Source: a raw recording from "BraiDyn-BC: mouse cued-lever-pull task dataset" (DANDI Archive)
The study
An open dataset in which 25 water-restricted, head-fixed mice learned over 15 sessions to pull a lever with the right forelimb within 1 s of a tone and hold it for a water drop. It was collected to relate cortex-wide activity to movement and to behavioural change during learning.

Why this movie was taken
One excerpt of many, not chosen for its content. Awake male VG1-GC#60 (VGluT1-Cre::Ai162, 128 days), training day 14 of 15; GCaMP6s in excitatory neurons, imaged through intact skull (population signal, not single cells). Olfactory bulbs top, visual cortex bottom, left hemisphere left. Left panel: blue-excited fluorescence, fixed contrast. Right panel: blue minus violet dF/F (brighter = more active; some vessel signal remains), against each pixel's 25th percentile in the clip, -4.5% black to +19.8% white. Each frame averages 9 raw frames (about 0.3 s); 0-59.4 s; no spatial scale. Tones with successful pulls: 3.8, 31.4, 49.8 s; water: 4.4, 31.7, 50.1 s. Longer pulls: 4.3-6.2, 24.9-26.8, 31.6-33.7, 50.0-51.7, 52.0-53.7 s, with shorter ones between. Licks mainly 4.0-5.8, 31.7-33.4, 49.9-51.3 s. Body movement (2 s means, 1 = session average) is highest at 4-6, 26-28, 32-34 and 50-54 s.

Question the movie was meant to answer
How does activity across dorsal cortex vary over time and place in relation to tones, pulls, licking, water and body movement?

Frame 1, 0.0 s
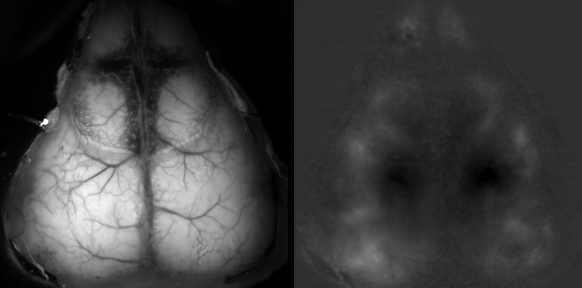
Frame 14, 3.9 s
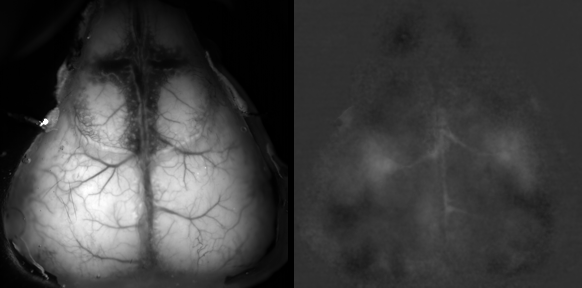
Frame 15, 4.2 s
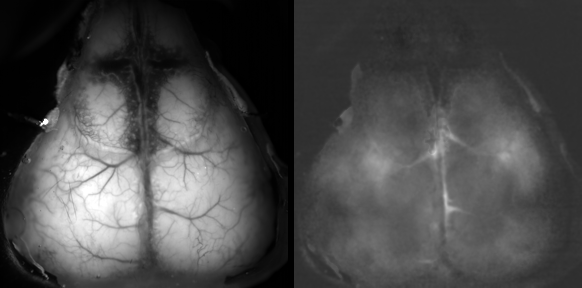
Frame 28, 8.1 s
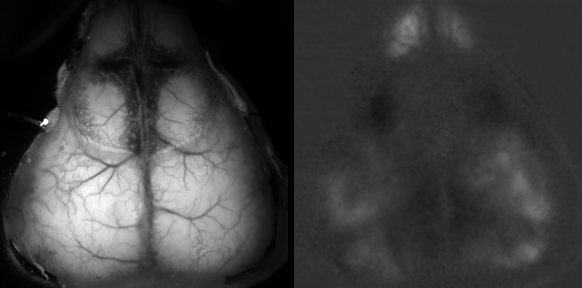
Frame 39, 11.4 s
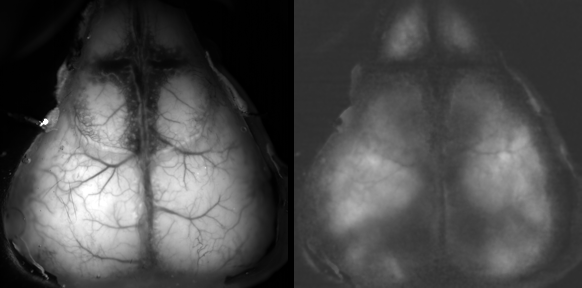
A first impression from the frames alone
One small cortical site is repeatedly silenced, once for about 3 s on the right only and into a cued pull. Frames: a compact dark focus sits at nearly the same right-hemisphere site at 0.0 and 1.5 s (with a left partner) and at 28.8, 30.3 and 31.5 s (without a comparably sharp one in the later frames). At 31.8 s a faint hole remains while cortex around it activates. A small bright focus lies close to this site at 40.5 s, so it is not simply dead or shaded tissue. Inference: a body-part module, perhaps hindlimb or trunk, may lose thalamic drive or be locally inhibited when one limb is unloaded or held still. This is sharper than a general quiet state, and a persistent one-sided hole surrounded by active cortex is not explained by the task. A focal vessel response is the main alternative.

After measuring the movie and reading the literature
One small brain patch stays quiet while neighbours stir
In one awake mouse, a small patch of touch cortex, possibly serving a hindlimb, stayed near its resting level on one side for about three seconds while its neighbours and its mirror patch were more active, and it was not weaker than its neighbours when the mouse next moved.

What could not be tested comes first: no hindlimb video or limb map was available, and the violet channel was inferred from the two panels. So the cause is open, and the count is small: 3 strong events, all in 1 mouse of 4. A test of one of my own claims also failed: the low state does not simply carry through movement.

Cortex of a resting mouse usually rises and falls as two mirror halves. Here one small right-hand patch stays low for about three seconds while its surroundings and mirror patch do not. It appears after movement ends near 27-28 s, holds its position within 1-2 px, and lies 2.7% below its ring against 0.6% on the left. A fixed rule finds this once in the main movie, right, frames 96-107; the opening seconds are dark on both sides, but do not pass that rule.

It is not made by the display. Blue alone shows it, for every baseline tried from the 10th to the 75th percentile (-0.97 to -1.76%). Inferred violet goes the other way, so blood is a poor source, though subtracting violet supplies about 45% of the corrected size. The 60-s excerpt and its own baseline make 'low' a relative word, averaging to 0.3 s hides any fast OFF periods, and black clipping hides the corrected floor. None of these would place a dip on one side only.

The same mouse's rest movie, registered by vessels, shows 2 more strong events, right and then left, within a few pixels of prediction. Its other task movie has 1 short, weak event. The 3 other mice have no long event; 1 has 2 brief candidates.

'Silenced' is too strong: the patch is low in its own range, but no lower than in general quiet. Nor is its next response reduced. At the cued pull it rises 11.2%, against 11.0% for the mirror and 9.9% for its ring. Over the three same-mouse movies, in 9 of 9 low-start cases the patch rose at least as much as its ring, although selecting low starts favours this. Contrast before movement predicts contrast after with a slope of only 0.27, so movement mostly erases the low state.

Position suggests hindlimb S1, and one still or unloaded hindlimb is the simplest cause; both are inference. Inhibition, local sleep and random regional variation remain possible. PMC6510533 is the nearest paper opened: largely bilateral ongoing activity. What is left as new is a one-sided, multi-second quiet patch in one mouse. The source passages read do not report it, and ten searches found no direct match.

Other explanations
(1) Active local inhibition or thalamic gating, about 15%: not needed, since the level is no lower than in general quiet, but clipping hides the corrected floor and an excitatory population signal cannot separate inhibition from lost drive.
(2) Local sleep-like OFF state, about 10%: local S1 OFF periods exist (PMC4686423), but last hundreds of ms; 0.3-s averaging cannot resolve them, so a run of them would look like a steady dip.
(3) Haemodynamics or optics as the source of the dip, about 10%: opposed by the inferred violet sign, the round shape off pial outlines and occurrence on either side. Against me: about 45% of the corrected contrast in the main event comes from subtracting violet, so its size is inflated by blood or 405-nm calcium crosstalk; the lag test could not separate these. Bright specks lie a few px from the right focus, but the site reverses sign.
(4) Cue anticipation or task suppression, about 5%: the dip starts about 3 s before the tone and 2 of 3 strong events are in the untasked rest movie.
(5) Ordinary random variation of regional activity with no body-part cause, about 15%: the site's overall homotopic correlation is ordinary, so it is not specially independent.

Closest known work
Nearest: PMC6510533 (opened passages). Wide-field voltage and calcium; ongoing activity largely bilateral, strongly so in S1, and additive with visual responses. Same: ongoing regional state before an event, left-right comparison. Differs: no one-sided S1 patch described in the passages read; here additivity was not supported. Left as new: only the one-sided, multi-second, roughly 16-px low state in limb-like S1.
PMC4686423 (opened passages): thalamic reticular activation gives local ipsilateral S1 slow waves and OFF periods in awake mice; induced, and with much shorter OFF periods.
PMC10097678 (opened passages): forelimb S1 proprioceptive responses, mostly phasic, occasionally tonic; forelimb and passive movement.
PMC6814845 (opened passages): hindlimb stimulation gives contralateral then ipsilateral S1 activation; evoked, anaesthetised.
PMC12358812 (opened passages): mesoscale GABA imaging; bilateral synchrony high in quiet wakefulness.
PMC12632314 (abstract only): induced local OFF periods in awake mice.

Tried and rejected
Additive carry-over through movement: tested over 66 onset-sides and not supported, slope 0.27; the main-movie pull, keeping about half its contrast, is the exception. Equal pull steps as a clean test: weak, because at two other main-movie pulls the right focus rose less than the left (7.3 against 8.4%, 8.9 against 13.5%). Lower homotopic correlation as a trait of this site: rejected, about the cortical median. Body-load explanation of the contrast: weak, r 0.07 right and 0.35 left in the main movie, though levels follow load at about 0.7. Vessel outline, shift, duplicates, saturation: rejected. Violet-blue lag: inconclusive. Strength ranking: the focus is not the strongest dark spot of the main movie; two larger minima lie beside the midline at 52.5 s in bright cortex. Search in other mice was unregistered, so absence is weak.

